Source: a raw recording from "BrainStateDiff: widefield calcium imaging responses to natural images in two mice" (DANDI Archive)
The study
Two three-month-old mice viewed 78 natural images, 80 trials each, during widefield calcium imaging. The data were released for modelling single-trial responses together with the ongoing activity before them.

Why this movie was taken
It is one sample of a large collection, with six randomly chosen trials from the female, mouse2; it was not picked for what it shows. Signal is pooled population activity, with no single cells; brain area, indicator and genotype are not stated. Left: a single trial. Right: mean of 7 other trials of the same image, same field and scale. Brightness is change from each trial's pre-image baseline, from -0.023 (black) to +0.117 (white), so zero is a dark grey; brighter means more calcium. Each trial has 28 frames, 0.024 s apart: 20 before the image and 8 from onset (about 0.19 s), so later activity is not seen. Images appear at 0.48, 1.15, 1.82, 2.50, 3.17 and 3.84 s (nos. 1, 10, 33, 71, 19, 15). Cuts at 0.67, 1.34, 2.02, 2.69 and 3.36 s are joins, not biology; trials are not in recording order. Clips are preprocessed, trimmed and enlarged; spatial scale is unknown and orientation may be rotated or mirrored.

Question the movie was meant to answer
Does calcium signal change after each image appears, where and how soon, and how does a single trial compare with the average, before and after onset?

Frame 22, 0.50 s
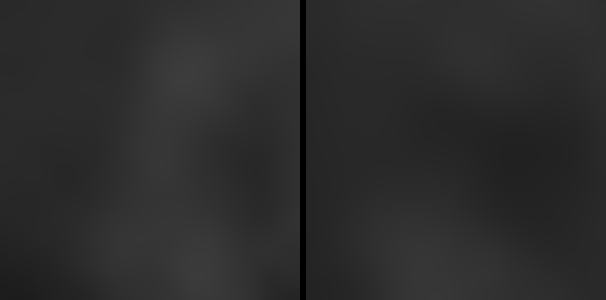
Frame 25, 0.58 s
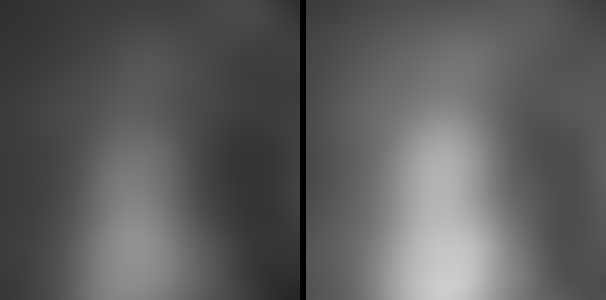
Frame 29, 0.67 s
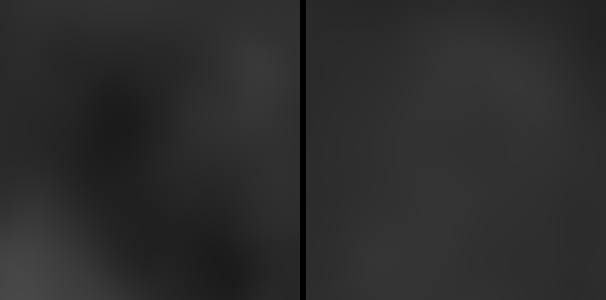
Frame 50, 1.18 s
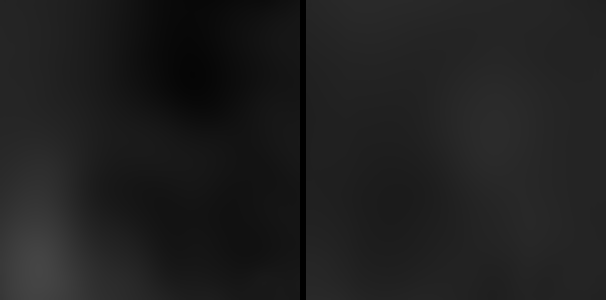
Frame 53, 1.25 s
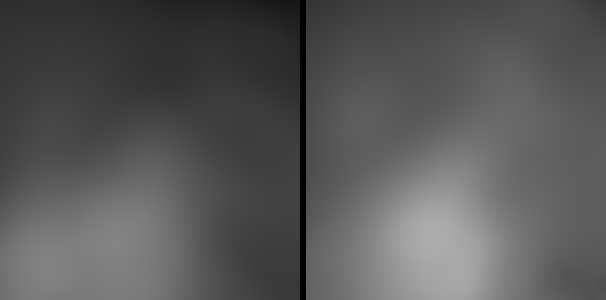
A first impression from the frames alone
The shape of the evoked zone seems to depend on the image, and single trials share some of that shape. Seen: the means differ in outline. Image 1 drives a long straight band. Image 33 drives a broad lobe with a shoulder on one flank. Image 71 drives an inner focus joined obliquely to an edge lobe on that flank. Image 19 drives a narrow inner focus leaning toward that flank. Image 15 drives a compact patch hugging the edge. The single trials for 33 and 71 repeat the shoulder and the inner-plus-edge arrangement. Known: mouse visual areas are retinotopic. Inference: each pattern may trace where the picture has local contrast, so image identity could be carried by shape even when size varies. The notes treat the zone mainly as one place and compare amplitude. Residual noise in seven-trial means could also alter outlines.

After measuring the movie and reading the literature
Each picture partly shapes the mouse cortex response
In two mice, the outline of the brain patch that lit up after a photograph, and not only its brightness, depended partly on which photograph it was: in 27 of 36 single viewings the shape resembled the average of other viewings of that picture more than it resembled other pictures' averages.

What could not be tested comes first. The pictures, area borders and map orientation are not in the movies, so the proposed cause, local contrast projected onto a retinotopic map, remains inference; six trials per movie do not allow the 78-image classifier. One named example also came out against the reader: the single trial for image 71 does not repeat its mean (residual r -0.27), and image 33 is only moderate.

A flashed photograph raises calcium within about 0.1 s in a zone at the bottom edge of the field. The means differ in outline: image 1 is a long band, image 15 a low patch. Each single trial is absent from the mean beside it, so the panels cross-validate each other. I removed mean level and the template common to other images, then compared shapes in 36 trials. Own image beat the average of other images in 15 of 18 trials in mouse2 (p 0.0001) and 12 of 18 in mouse1 (p 0.004). Shuffling only within movies, and projecting out pre-image maps, leaves both mice significant. The effect appears after onset, though mouse2 shows weak pre-image agreement in some windows.

In mouse2 the shared feature is mostly how far the zone reaches from the edge (rho 0.84; centroid row 0.90), not width or lateral position. Mouse1 shares reach (0.71, corrected p 0.004); its row and lateral position are weaker and lose significance within movies. Amplitude and latency do not account for this. Across independent splits only two images recur: 71 agrees in reach and in-zone shape (rank 3 of 17), less so after removing the first component; 67 is mixed. Only 21-23% of single-trial shape variance is image-shared, so individual shoulders should not be over-read.

Averaging cannot create the result, because the trials are disjoint; widefield blur raises all correlations alike. Shared sessions are the main remaining artefact, since trial order is unknown. Recruitment of different visual areas is a live biological rival to place within one map.

The record reports no such analysis and no paper was found. The nearest opened paper shows reliable widefield responses to natural movies in mouse visual cortex with retinotopic maps; cat dye imaging shows natural patches mapped by vertical position. What is left as new is modest: amplitude-independent shape identity in single widefield trials of flashed photographs, in two mice. Additive ongoing activity may explain the misses. The decisive next step is to regress reach on the vertical contrast profile of all 78 images.

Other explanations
1) Residual noise in the means. For: a third to over half of mean-map shape variance is unshared; 9 of 36 trials do not favour their own image; single trials 71 and 15 fail. Against: p 0.0001 and 0.004 between disjoint trials. As the whole effect <3%; as the source of individual shoulders and leans, about 60%.
2) Amplitude in disguise. For: stronger responses could spread. Against: reach is unrelated to peak in mouse2 (rho 0.07, -0.05) and only weakly in mouse1 (0.24, -0.21); effect survives amplitude-map removal. <5%.
3) Latency seen as shape. For: in mouse1 row and latency correlate at 0.39 (means) and 0.28 (singles). Against: partial row rho given latency 0.89 (mouse2), 0.62 (mouse1). <5%.
4) Same-image trials sharing a session, order or ongoing state. For: session assignment unknown; weak pre-image similarity in mouse2; cross-split evidence rests on two images. Against: absent in mouse1, survives projecting out pre-image maps, rises after onset, holds within movies. About 6%.
5) Different mix of visual areas rather than place in one map. For: the image 1 band could cross a border. Against: nothing decisive; no borders available. About 20%, may coexist.
6) Projection, averaging, excerpting or display. Widefield projection blurs and smooth maps inflate raw correlation (own 0.91, other 0.87 raw), but equally for all images. Averages exclude the single trial, so cannot copy its shape. Six-trial excerpts limit power. Brightness scale differs by movie, but within-movie permutation removes that. Some single trials clip slightly (up to 2%). <3%.
7) Gaze, vessels, hemodynamics. No gaze or vessel data. Fixed structure is removed by the template; random gaze would lower agreement. <3%.

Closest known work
NEAREST, opened (passages): PMC7366664, Sit & Goard 2020: mouse widefield GCaMP; pixels respond reliably to repeated natural movies, with retinotopic maps and an elevation asymmetry. Same: reliable image-locked widefield responses in retinotopic cortex. Left as new: amplitude-normalised shape of single responses to flashed still photographs, within 0.2 s, matched to disjoint trials; not in the passages read.
PMC3829195, opened (passages): cat voltage-sensitive dye; natural-movie patches activate cortex according to vertical position, with changing extent and peak. Same principle; cat, apertures, trial averages.
PMC6141231, opened (passages): mouse V1 intrinsic maps separate adjacent stimulus positions; gratings, anaesthesia, learning.
PMC5218535, opened (passages): widefield retinotopic maps in GCaMP6 mice; checkerboards.
PMC6510533, opened (passages): ongoing activity adds to widefield visual responses; could explain single trials that miss their mean.
PMC7018721, listing only, not opened: natural images decodable from V1 cells by two-photon imaging; cellular.

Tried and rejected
Saturation (small). Offset and amplitude (removed). Latency. Scale or partition differences between movies (within-movie permutation). Pre-image state: projected out; weak pre-image agreement in mouse2 remains on record. An earlier frame-by-frame plot used a different template step before and after onset; repeated with one pipeline in a check, same conclusion. Width is not shared in either mouse (0.25, 0.22); area is not significant after correction (0.51, 0.51; p 0.066, 0.061). Tilt dropped as unstable in round zones. Reach was picked after looking, so it was corrected over five features. Not possible: 78-image classification, comparison with image contrast, mouse-to-mouse registration.

